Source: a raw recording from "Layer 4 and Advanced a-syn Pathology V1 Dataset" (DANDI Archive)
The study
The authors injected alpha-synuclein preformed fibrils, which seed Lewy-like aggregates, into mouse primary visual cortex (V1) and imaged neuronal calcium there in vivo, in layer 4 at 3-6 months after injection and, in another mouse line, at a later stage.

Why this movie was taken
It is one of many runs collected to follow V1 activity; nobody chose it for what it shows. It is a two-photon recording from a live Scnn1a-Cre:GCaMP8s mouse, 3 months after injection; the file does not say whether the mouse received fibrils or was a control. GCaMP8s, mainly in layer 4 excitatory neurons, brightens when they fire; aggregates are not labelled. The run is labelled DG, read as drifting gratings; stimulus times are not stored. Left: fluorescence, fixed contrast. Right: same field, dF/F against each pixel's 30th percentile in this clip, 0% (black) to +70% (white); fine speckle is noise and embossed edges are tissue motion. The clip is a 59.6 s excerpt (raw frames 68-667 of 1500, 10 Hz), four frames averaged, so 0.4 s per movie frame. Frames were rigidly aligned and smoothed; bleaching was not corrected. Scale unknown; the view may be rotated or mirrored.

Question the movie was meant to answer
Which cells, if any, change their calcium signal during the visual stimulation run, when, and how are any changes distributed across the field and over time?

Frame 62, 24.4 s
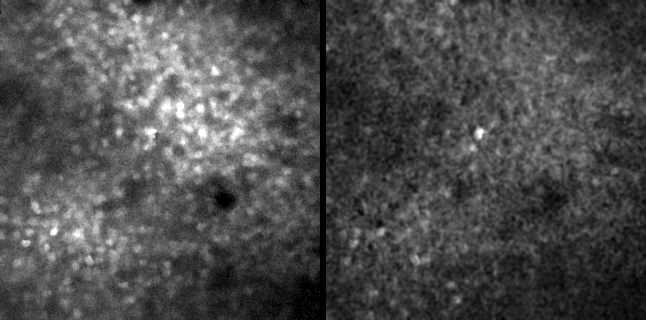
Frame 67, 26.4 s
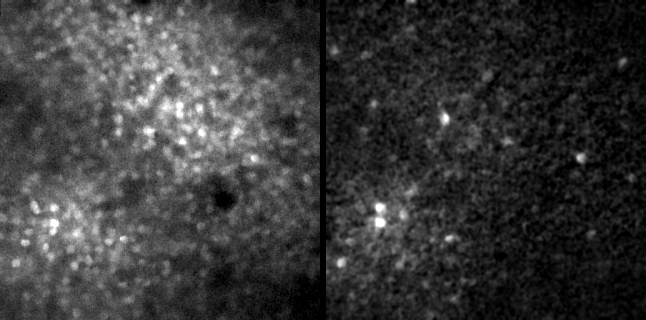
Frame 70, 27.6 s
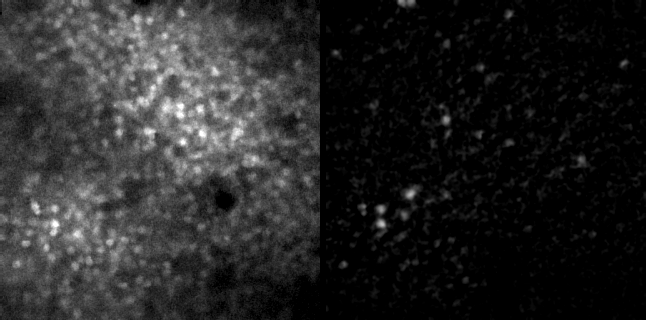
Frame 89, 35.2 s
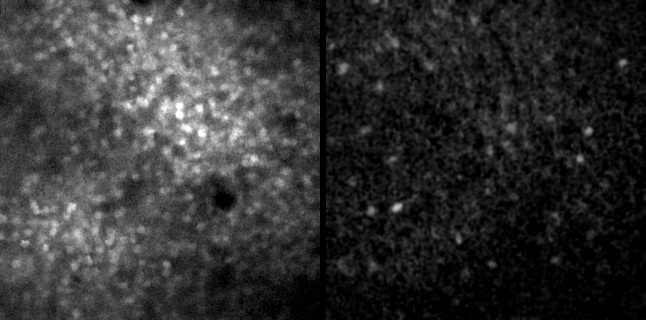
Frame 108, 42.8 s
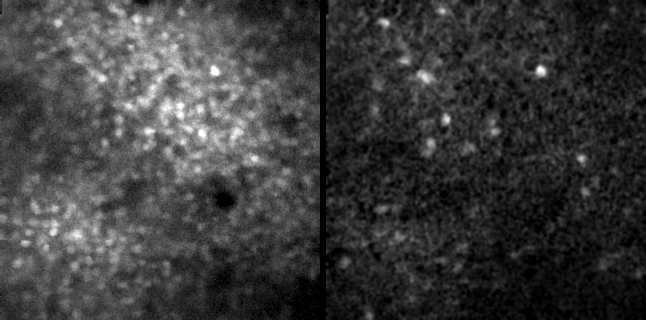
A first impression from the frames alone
One layer 4 neuron seems to be recruited about every 4 s, with partners that recur at whole multiples of that interval. Seen: a soma at one fixed position near the vessel is raised at 26.4 s, weakly at 30.4 s, again at 34.0-35.6 s, at 38.4-38.8 s and at 42.4-42.8 s. The larger-patch soma that fires with it at 26.4 s is also bright at 42.4 s. The far-side larger-patch soma that peaks at 42.8 s is already raised at 30.4 s. The notes link only the 26.4 and 38.4 s events and find no rhythm in the shared signal, but a rhythm could sit in selected somata. Inference: repeated gratings with a cycle near 4 s would give this in a tuned cell; a slow spontaneous or arousal rhythm is an alternative. The spacing is approximate, the events differ in strength, and the contact sheets sample frames unevenly, so chance is a real possibility.

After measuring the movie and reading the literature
Neurons follow a hidden four-second stimulus clock
The roughly 4-second rhythm is not proven in the one neuron picked out, but a 4.0-second cycle appears in 130 of 635 active cells across five visual-stimulation recordings and in only 1 of 221 cells in one recording without a stimulus, so it most likely reflects the timing of the display.

The first reader saw one neuron beside a vessel that seemed to fire about every 4 s, with partners returning at multiples of that interval. The decisive test, alignment to the stimulus, cannot be run because stimulus times are not stored. The rhythm is also not established in this neuron alone. It is raised at all five listed times, at one position, but some events fall off the beat. A test fixed at 4.0 s gives p = 0.0015, while leaving the period free gives p = 0.21. Neither partner is periodic by itself (p = 0.22, 0.64). At this cell's estimated position in the spontaneous run there is no 4 s power, although identity across a month is uncertain.

The population is clearer. In 5 of 5 grating clips from four mice, single-cell activity has a line at 4.0 s; 130 of 635 detected active cells are locked to it at p<0.01, where about 6 are expected. In the one spontaneous clip it is 1 of 221. Each cell's preferred moment, measured in one half of a clip, recurs in the other half at 4.0 s (mean r 0.11-0.35) and hardly or not at all at six other periods. Strength varies: in mouse 1302 only 7 of 270 cells survive correction. Two opposite phase groups are supported only in the two runs of mouse 1086.

Could processing make this? Ten movie frames are exactly 4 s, but the spontaneous clip had the same averaging, excerpting and encoding and lacks the line, and frame statistics show no ten-frame pattern. Four-frame averaging would pass a 2.25 Hz signal to the 4 s line at only about a tenth of its size; a 2 Hz drift could add to the 2 s line. Light from the screen is a fair concern, since the field mean and non-cell regions also cycle. Yet the modulation scales with tissue brightness, and locally subtracted cells exceed background in four of five clips. Small stimulus-linked motion is not fully excluded.

The best explanation is the clock of the visual display, the first of the reader's two alternatives; a spontaneous or arousal rhythm is unlikely, on a single no-stimulus control. That this neuron is special, that it is tuned to orientation, or that the partners form a recurring group is not supported: cells sharing a clock will coincide at its multiples. Grating-driven layer 4 responses are well established (PMC7092962; PMC6971207). What remains is practical: the missing cycle length can be recovered from the recordings.

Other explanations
1) Chance in one selected cell: about 0.3 for the named cell (scan p = 0.21; events chosen by eye); rejected for the population.
2) Slow spontaneous or arousal rhythm (0.03): against, the same 4.0 s in 4 mice and none in the spontaneous run. Sensitivity limit: 4 s pulses of 3 SD injected into spontaneous cells are found in 91% of cells if present every cycle, 25% if in half the cycles, 6% if in 30%; so sparse locking in single spontaneous cells would be missed.
3) Codec, averaging or excerpting (0.03): 4.0 s is exactly 10 movie frames. Against: same pipeline without the line in the spontaneous run; no duplicate frames; no consistent 10-frame pattern in noise or frame differences. Aliasing from 0.4 s frames: a 2.25 or 2.75 Hz signal would appear at 4 s but at gain 0.10-0.12; a 2 Hz grating drift would appear at the 2 s line at gain 0.25. So the 2 s harmonic could be partly an alias; the 4 s line probably is not.
4) Monitor light as sole cause (0.05). For: whole-field mean cycles at 4 s (5.5-18 times neighbours) and 200 non-cell ROIs also show the line (1.5-2.4; 0.89 in spontaneous). Against: annulus subtraction removes uniform light; cells are stronger than background in four of five movies (3.9 v 2.4 here; 1302 is 1.6 v 1.7, so not separated there); fold size scales with tissue brightness (12.8 in dim, 42 in bright tissue here). Vessel unusable, clipped at black.
5) Stimulus-locked motion (0.03): shifts at most 0.5 px, but shift line ratios are 1.4-1.7 in four of five grating movies, so a small contribution is not excluded.
6) Fibril-induced rhythm (<0.02): treatment unknown; not in the spontaneous run.

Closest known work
NEAREST: PMC7092962 (opened, passages): two-photon V1, drifting gratings; about 90% of layer 4 neurons respond. Same: grating-driven layer 4 calcium signals. Differs: 6.5 s gratings with 13 s blanks, known times, no fibril study.
PMC6971207 (opened, passages): includes Scnn1a-Cre layer 4 imaging, 3 s drifting gratings with 5 s gray, 0.5 Hz phase reversal. Same: layer 4 cells under periodic gratings; differs: known times, no fibrils.
PMC8643497 (opened, passages): striatal fibril-seeded mice, layer 2/3 somatosensory cortex at 10 Hz; more spontaneous activity and synchrony; no gratings in the passages read.
PMC11785254, PMC11507930 (opened, passages): fibril/inclusion models; no grating-locked V1 data in the passages read.
LEFT AS NEW: no biology; only that this dataset's missing cycle length, about 4.0 s, can be recovered from the recordings.

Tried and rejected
Autocorrelation of pooled onset counts: no 4 s peak above cell-wise circular shifts in the main movie. That null keeps each cell's own 4 s line, and cells with different phases partly cancel in the sum, so single-cell spectra, window rotation and split-half folding were used. 10- and 12-frame codec patterns: not found. Direction sequence from cycle similarity: nothing. Vessel as light-leak control: clipped. Fold amplitude of mean brightness as such: the spontaneous run also gives 2.7-3.3% against 3.8-8.1% in grating runs, so this measure alone separates them poorly. Two opposite phase groups as a general feature: supported in only 2 of 5 grating clips, so narrowed. Matching to the second grating run: not credible.

